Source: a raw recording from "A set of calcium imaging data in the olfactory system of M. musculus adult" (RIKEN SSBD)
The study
The authors use in vivo two-photon GCaMP imaging at several stages of the adult mouse olfactory system and compare activity during nasal airflow with activity during odors at several dilutions.

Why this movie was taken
It is one of many odor recordings. The mouse is tracheotomized and artificially sniffed, one cycle per 0.6 s (inferred). The cells are olfactory bulb mitral/tufted cells expressing GCaMP3 (brighter when calcium rises), probably their dendrites in glomeruli (inferred). The odor is "Hex" 1:100 (hexanoic acid or hexanal; read from the file label), given for 12 s. Stimulus times were not recorded; onset near 55 s is inferred from signal timing in sampled trials of the series, so offset would be near 67 s. Both panels show the same 223 x 24 µm strip, 0.66 µm per pixel. Top: fluorescence, lightly smoothed. Bottom: dF/F against the mean of 48-53 s, with 4 µm blur: black no change, red +30%, yellow +80%, white +150% or more, blue -25%, cyan -50%. There are 305 frames, 0.092 s apart, each the mean of 3 scans, covering 48.0-75.8 s of an 81 s recording. Detector offset, motion and bleaching are uncorrected.

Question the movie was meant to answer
Does mitral/tufted cell calcium change around the odor exposure, and if so when, where in the strip, and with what relation to the sniff cycle?

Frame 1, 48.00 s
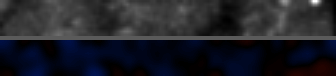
Mitral and tufted cells are the olfactory bulb's output neurons. Each typically sends an apical dendrite into one glomerulus, where axons of sensory neurons sharing one odorant receptor release glutamate onto its tuft. Depolarization and spiking let calcium into the dendrites, and GCaMP3 reports that rise, while periglomerular and granule cell inhibition can hold activity down. Artificial sniffing draws air through the nose every 0.6 s, and in other work airflow alone can drive the sensory neurons rhythmically. The experiment therefore asks what hexanoic acid or hexanal adds to, or subtracts from, that airflow-driven activity; odor is expected near 55 s.

The cells are now in the pre-odor state. Resting GCaMP3 fluorescence forms broad, mottled neuropil, probably tangled dendritic tufts of neighbouring glomeruli, separated by a dim gap that could be a blood vessel or sparsely labelled tissue. A thin bright process and two compact bright spots nearby are probably a dendrite and either cut dendrites or small cell bodies. Calcium lies close to its baseline mean: most of the strip is slightly below it, and one patch beside the bright process is slightly above. Sniff-phase fluctuation, noise or slight motion could each explain such small differences, and one frame cannot show rhythm.

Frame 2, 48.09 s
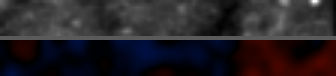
The dendrites beyond the dim gap may be starting a small shared calcium rise, while those on the other side stay near or slightly below baseline. Within 0.09 s, the weak elevation beside the bright process has spread over most of that territory as far as the gap, reaching only about a tenth above baseline. A glomerulus could behave this way: its tufts share sensory input and are electrically coupled, so one airflow-driven volley would depolarize them together, while a neighbouring glomerulus with a different receptor could respond weakly or at another sniff phase.

Odor is not expected for about 7 s, so airflow or spontaneous firing is the likelier drive if the rise is real. GCaMP3 can begin to brighten on this timescale, but one step this small could also be noise or a slight focus shift. The bright spots hold their positions, which argues against a large sideways movement. Return at about 0.6 s intervals would support sniff coupling.

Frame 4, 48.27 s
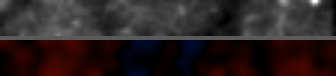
The dendrites may now be weakly active in more than one glomerulus, at slightly different times. Calcium beyond the dim gap was already a little above baseline; over about 0.2 s the tufts at the far end of the strip also rise, from near baseline to roughly a tenth above it, while those in between stay at or slightly below baseline. At first the newly raised area ends near a second, fainter dim band in the neuropil, so the earlier two-way split across the main gap was too simple: three territories seem likelier.

Staggered timing could arise because each glomerulus receives a different receptor input, with its own airflow sensitivity and local inhibition. That remains a guess. The rise lasts two consecutive frames and the bright spots stay put, which counts slightly against pure noise or sideways movement, but focus drift could still contribute. The elevation beyond the gap is already patchier and fading beside it. Less than half a sniff cycle has passed, so rhythm cannot yet be judged.

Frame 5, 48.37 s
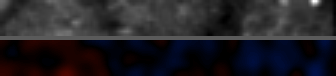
The dendrites beyond the main gap have lost their weak elevation: within 0.09 s their signal goes from about 4% above baseline to about 3% below it, and much of the middle neuropil is also a little under. The tufts at the far end are fading too, but more slowly, and remain about 3% above baseline.

This would be the falling phase of the small airflow pulse proposed earlier, with the far-end tufts again trailing those beyond the gap by about one frame. Once the sensory neurons stop releasing glutamate, dendrites pump calcium out and GCaMP3 releases it; in beating heart cells GCaMP3 fluorescence decays in roughly 0.22-0.25 s [PMC4630588]. A loss of about seven points in one frame is quick for that but possible, because the baseline mean includes active sniff phases and the quiet level must lie below it.

Noise or a slight focus shift remains possible, since the thin bright process looks more broken up here, although the bright spots stay in place. Less than one 0.6 s sniff has passed, so a return around 48.7 s would be the first useful test.

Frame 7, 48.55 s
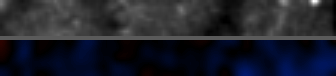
The dendrites are back near or slightly below baseline calcium throughout the strip, so no territory is clearly active now. The far-end tufts have lost their weak elevation in steps over nearly 0.3 s, from about 5-6% above baseline at 48.27 s to about 3% below. That gradual fall suits calcium clearance and GCaMP3 unbinding, so these tufts remain a reasonable candidate for a small airflow response.

Beyond the main gap, the dendrites dip together to roughly a tenth below baseline near 48.46 s, then half recover by 48.55 s, while the compact bright spots hold their positions. A quiet sniff phase would do this: the reference averages active and quiet phases, so a value below it need not mean inhibition. Slight axial tissue movement, perhaps from pulse or breathing, could also dim a territory, but it would have to spare the middle neuropil, which stays within about 3% of baseline. A renewed rise beyond the gap around 48.6-48.8 s would favour sniff coupling.

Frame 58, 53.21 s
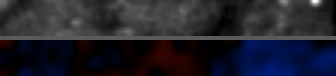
The dendrites remain in their pre-odor, airflow-only state: after nearly 5 s, no territory has settled at a higher or lower calcium level. Within that steady level, the tufts beyond the main gap have cycled regularly at about 0.6 s, one cycle per sniff, swinging from roughly 8-10% below baseline to 5-9% above. The latest runs from a trough at 52.66 s to a crest at 52.94 s and is nearly back down by 53.21 s. The far-end tufts follow the same rhythm at about half the size and lag by roughly 0.07 s, whereas the middle tufts barely show it.

Airflow-driven glutamate input would explain this: sensory neurons respond mechanically to nasal pressure changes in other work [PMC8007577], and their strength and timing can differ with the receptor that each glomerulus serves. Sniff-locked tissue movement would be expected to reach the equally textured middle neuropil, and the strip slips sideways by well under half a micrometre, so movement now looks the weaker explanation, although no calcium-insensitive marker excludes a local axial component. Odor must exceed this rhythm.

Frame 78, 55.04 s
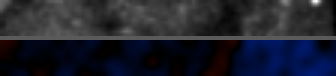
The dendrites still show no odor response at the expected onset: the low calcium signal beyond the main gap at 55.04 s is no deeper than the dip at 54.49 s, so it need not mean inhibition. Odor may not have reached the receptors, or sensory transduction and GCaMP3 may still be lagging.

The tufts beyond the gap have completed three more cycles of about 0.6 s. In the last, they climb over 0.2-0.3 s to about 3% above baseline by 54.77 s, then fall to about 7% below by 55.04 s. The far-end tufts crest about one frame later, and the middle tufts stay within a few percent of baseline without a sniff pulse.

The waveform suits calcium: the rises take about 0.2-0.3 s and the falls mostly somewhat longer, about 0.3-0.4 s, as expected if each airflow volley depolarizes the tufts and calcium then clears. Regular timing, this shape and the quiet middle together favour a small sniff-driven calcium rhythm in the two outer territories. Some sniff-locked movement beneath it cannot be excluded.

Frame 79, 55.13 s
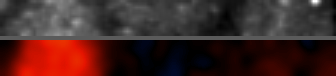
The far-end glomerulus has probably just begun its odor response. Within one 0.09 s frame, its mitral/tufted dendrites go from about baseline to roughly 30% above it, several times their earlier sniff-linked swing. The rise is nearly even across some 50-55 µm, a plausible glomerular width, and stops at the fainter dim band. This supports the earlier idea of a separate third territory there.

Sensory neurons sharing a receptor for this odor would release glutamate together, and electrically coupled tufts fed by the same axons would fire as a unit. So steep a GCaMP3 rise suggests a synchronized burst, perhaps on the first odor-carrying inhalation, though that breath was not recorded. These tufts, which trailed those beyond the gap during plain airflow, now lead them, as a strong chemical drive could make them.

The middle tufts stay near baseline, so their receptors may not bind this odor well. Those beyond the main gap return to about 4% above baseline, as their usual cycle would predict. Focus shift is an unlikely cause of so large and confined a change, but persistence must confirm it.

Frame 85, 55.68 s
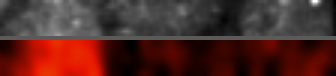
The far-end glomerulus has completed what looks like its first odor-driven calcium pulse, and the glomerular territory beyond the main gap has joined it more weakly. The far-end dendrites climb to roughly 60% above baseline by 55.32 s, then decline more slowly, still holding about 30% at 55.68 s. A fast rise and slower fall suit a synchronized burst followed by calcium clearance and GCaMP3 unbinding. That persistence supports a real response.

The tufts beyond the gap rise about one frame later, peak near 23%, then fall to a little under a tenth above baseline. The last note treated their start as the usual cycle, but this pulse is about twice the size of the earlier swings and stays above baseline where that cycle would dip, so odor probably added calcium. Weaker receptor affinity or stronger local inhibition could explain the smaller size.

The middle tufts also change, though little: over the last few frames they lift to about 5% above baseline without a pulse, slightly above anything they showed during airflow alone. They may receive weak, unsynchronized input, or some out-of-focus or scattered light from their active neighbours. Renewed outer rises near 55.7-55.9 s would support sniff-by-sniff drive.

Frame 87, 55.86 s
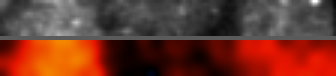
The far-end glomerulus has probably begun a second odor-driven pulse, one sniff after the first. Its dendrites climb from about 30% to 50% above baseline over two frames, and the rise resumes about 0.6 s after the first onset at 55.13 s, in the window predicted for sniff-by-sniff drive. Each inhalation would bring a fresh glutamate volley from the sensory neurons, and because calcium had not cleared, the new rise starts from an elevated floor. It is less steep than the first, perhaps because release is less synchronous or partly suppressed by presynaptic inhibition.

The tufts beyond the main gap rise from a little under 10% to roughly 27%, already slightly above their first peak. The step falls at the phase of their airflow-only rhythm and is only a little larger than that swing, so odor mainly seems to lift the whole cycle: the raised level is the clearer evidence for added calcium. The middle tufts hold their faint elevation of about 5% without a pulse, which argues against a strip-wide artifact and supports glomerulus-specific input.

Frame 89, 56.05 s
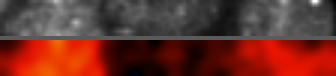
The far-end glomerulus is probably past the peak of its second odor-driven pulse. Its dendrites hold about 50% above baseline through 55.96 s, then ease to roughly 40% by 56.05 s, a slope similar to the fall after the first pulse and suited to calcium clearance and GCaMP3 unbinding. The two peaks lie about 0.6 s apart, which strengthens the case for one glutamate volley per sniff. The second pulse is smaller, adding only about 15-20% and stopping below the first peak; presynaptic inhibition of the sensory terminals, receptor adaptation or periglomerular inhibition could each do this, but two pulses cannot separate them.

The tufts beyond the main gap peak near 27% around 55.96 s and have slipped only slightly. Their airflow-only dip would recur at about 56.2-56.3 s, so staying clearly above baseline then would confirm that odor has added calcium to the rhythm. The middle tufts hold a faint, steady elevation of about 5-6%, with no pulse of their own.

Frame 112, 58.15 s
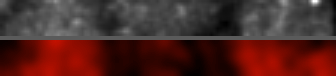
The glomeruli are still being driven sniff by sniff about 3 s into the probable odor response, but the far-end one is adapting. The two main frames fall at different sniff phases, so peaks and troughs are the fair comparison. The far-end dendrites held nearly 50% through the third pulse, at 56.50 s, then weakened to near 40% at 57.69 s, against about 60% for the first, and they sink to about 14% by 58.06 s, where the first trough held about 30%. Less glutamate per sniff, through receptor adaptation or presynaptic inhibition, or stronger local inhibition could explain both.

The tufts beyond the main gap still peak near 30%, so the weakening is glomerulus-specific. Their trough, about 5%, lies above the pre-odor dip, which supports added calcium. The falls take 0.3-0.4 s in both territories, as calcium clearance and GCaMP3 unbinding would allow (roughly 0.22-0.25 s decay in heart cells [PMC4630588]), so movement need not be invoked.

Both rise again to about 17-19% by 58.15 s, five sniffs after onset, which supports continued sniff locking. The middle tufts hold a faint, steady 5-6% without pulses.

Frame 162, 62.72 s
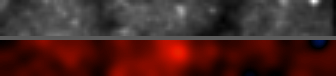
The glomeruli are still driven sniff by sniff about 7.5 s into the probable odor response, but its distribution has changed. The far-end dendrites now peak near only 20% above baseline at 62.54 s and sink to about baseline at 62.27 s. They no longer hold calcium between sniffs, which extends the adaptation seen earlier. Those beyond the main gap have weakened far less: they peak at about 20-23%, again about one frame ahead of the far-end ones, as before odor.

The middle tufts have climbed slowly from about 5% to 10-12% above baseline through the whole cycle, and reach about 17% at 62.72 s, most around a compact bright spot near 30-35%. They brighten as their neighbours dim. Slow recruitment of the cells, with input arriving at a later sniff phase or released as inhibition wanes, could explain this. The strip has slipped sideways by roughly a micrometre at most, enough to explain why one edge of the brightest spot beyond the gap falls below baseline, but hardly a graded rise across a whole glomerular territory. Axial drift remains possible, and persistence after odor would favour it.

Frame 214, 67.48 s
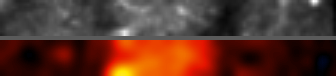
The odor response has shifted to the middle glomerulus about 12 s after onset. Its dendrites gain calcium in steps: separate pulses near 62.9 and 64.0 s, a rise to a sustained level of about 30% at 65.2-65.3 s, and now a surge from about 31% to 47% within 0.2 s. A bright spot at their edge, perhaps a tufted cell body or dendrite, reaches 70-80%. The elevation fills one territory between the fainter dim band and the main gap, and no sideways jump accompanies the steps, so the earlier leaning toward focus drift is weaker, although that spot and a curved process are newly distinct.

The middle tufts crest roughly half a sniff out of step with those beyond the gap, so a later-phase input or release from inhibition could drive them. The surge comes just after the expected offset, about 67.1 s, and could be a response to odor removal, as occurs in some glomeruli of the lateral bulb [PMC6768483]; slow receptor recruitment or waning inhibition could explain the earlier growth. The far-end dendrites now peak only about 10% above baseline. Those beyond the gap still cycle, from about baseline to just under 20%, a slightly larger swing than before odor.

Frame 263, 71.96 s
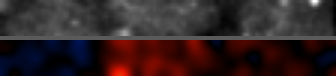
The middle glomerulus has lost most of its late response, but only after outlasting the expected offset by about 2 s. Its dendrites plateau at 50-60% above baseline from 67.6 to 68.9 s, with small crests that alternate with those beyond the gap, and the active territory widens slightly toward the gap. They then drop to about 31% by 69.3 s, drift down to about 20%, and drop again to about 12% by 71.96 s. A synchronized group of dendrites ending a prolonged burst would fall this way, and halving within half a second fits GCaMP3 unloading. The plateau straddles offset, so a response to odor removal is a strong candidate beside odor lingering in the nose. No sideways jump accompanies either drop, though axial movement was not recorded.

The edge spot, which exceeded 90%, is still about 27% up.

The tufts beyond the main gap keep odor-sized pulses of 20-27% until about 69.1 s, then sink sniff by sniff until they swing only from about 7% above to 6% below baseline, so their added odor component has faded last. The far-end dendrites show at most faint sniff ripples and lie slightly below baseline; weak inhibition, bleaching or drift could each cause that.

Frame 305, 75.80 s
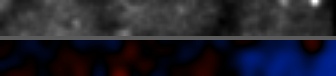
The odor response has now almost disappeared, about 8-9 s after the expected offset, while the dendrites beyond the main gap have fallen below their pre-odor level. The middle dendrites decline from about 12% above baseline to about 1%, and their edge spot falls to roughly 10%. This supports late calcium clearance after lingering odor or firing, and weakens residual drift as the explanation for most of the earlier remainder.

Beyond the gap, the tufts swing only between about 12% and 4% below baseline in the last sniff. Their crest near 75.6 s no longer reaches baseline, so sniff phase alone cannot explain the drop, but the 0.6 s rhythm itself persists at somewhat reduced size. Post-odor inhibition or adapted, weaker airflow-driven input could lower calcium and shrink the rhythm; slow axial drift could too. Bleaching alone fits poorly, because the brightest spot there stays near baseline and the middle dendrites return to theirs rather than below it.

The far-end dendrites hover around or just below baseline, with faint sniff ripples but no odor-like pulse.

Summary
Mitral and tufted cells gather sensory-neuron glutamate in glomeruli, and GCaMP3 reports the resulting dendritic calcium. Before odor (48-55 s), mean calcium was steady, but the tufts beyond the main gap swung from about 9% below to 6% above baseline once per 0.6 s sniff; the far-end tufts did so at half the size, about 0.07 s later, and the middle tufts hardly at all. At 55.13 s the far-end dendrites abruptly rose, reaching about 60% by 55.32 s, probably because odor recruited a strongly tuned glomerulus. They pulsed with every sniff while adapting to peaks near 20% by 62.5 s and about 10% by 67 s. Tufts beyond the gap peaked at 23-30% from the first sniffs and kept pulsing until about 69 s. The middle dendrites rose to a steady 5-6% within the first sniff, crept to 10-12% by 62 s, then stepped up to about 30% at 65.2 s and 50-60% from 67.5 to 68.9 s, while their edge spot exceeded 90%. They fell in steps near 69.1 and 71.9 s. By 75.80 s the odor response was almost gone, with signal below baseline beyond the gap.

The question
The movie answers it, with limits. Calcium signal changes near the expected onset: the far end first, the tufts beyond the gap one frame later, and the middle weakly at once and strongly only after 62 s. Both outer territories follow the sniff cycle before, during and, more weakly, after odor; odor lifts and enlarges that rhythm. Its timing and its fairly quick rise with a longer fall suit calcium, and the nearly silent middle argues against whole-tissue movement. Once recruited, the middle crests roughly half a sniff out of step with its neighbours. Three repeat trials show the same sequence: far-end onset at 54.95-55.22 s, a weak early middle rise, and a middle surge 11.9-12.2 s after onset in all four trials. Chance drift is therefore unlikely to have made the late response. Stimulus times, breathing and axial movement were not recorded, so exact latencies, inhalation phase and small movement contributions remain open.

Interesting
1. The middle surge is tied to about 12 s after onset, when odor should end. It could be a response to odor removal, reported for some lateral-bulb glomeruli [PMC6768483], or release from inhibition as neighbours adapt. Confidence that it is a real, odor-timed response is moderate to high; the cause is unknown. Varying odor duration and recording the valve would separate these.

2. The far-end dendrites adapt from about 60% to near baseline while those beyond the gap keep pulsing. Receptor adaptation, presynaptic inhibition or local inhibition could act glomerulus by glomerulus. Confidence in the adaptation is high, in its mechanism low; imaging sensory terminals and mitral/tufted dendrites together, with GABA-B blockade, would help.

3. The middle territory and its edge spot rise and fall in steps, at partly different times in the repeats. Prolonged, synchronized bursting of coupled dendrites could do this. Confidence is moderate; sparse labelling and a calcium-insensitive red marker would test it.

4. Signal beyond the gap ends about 4-12% below baseline, and all four trials show this undershoot. Post-odor inhibition or weaker airflow input could cause it, as could slow drift or bleaching. Confidence is low; blank trials and GABA-A blockade would help.

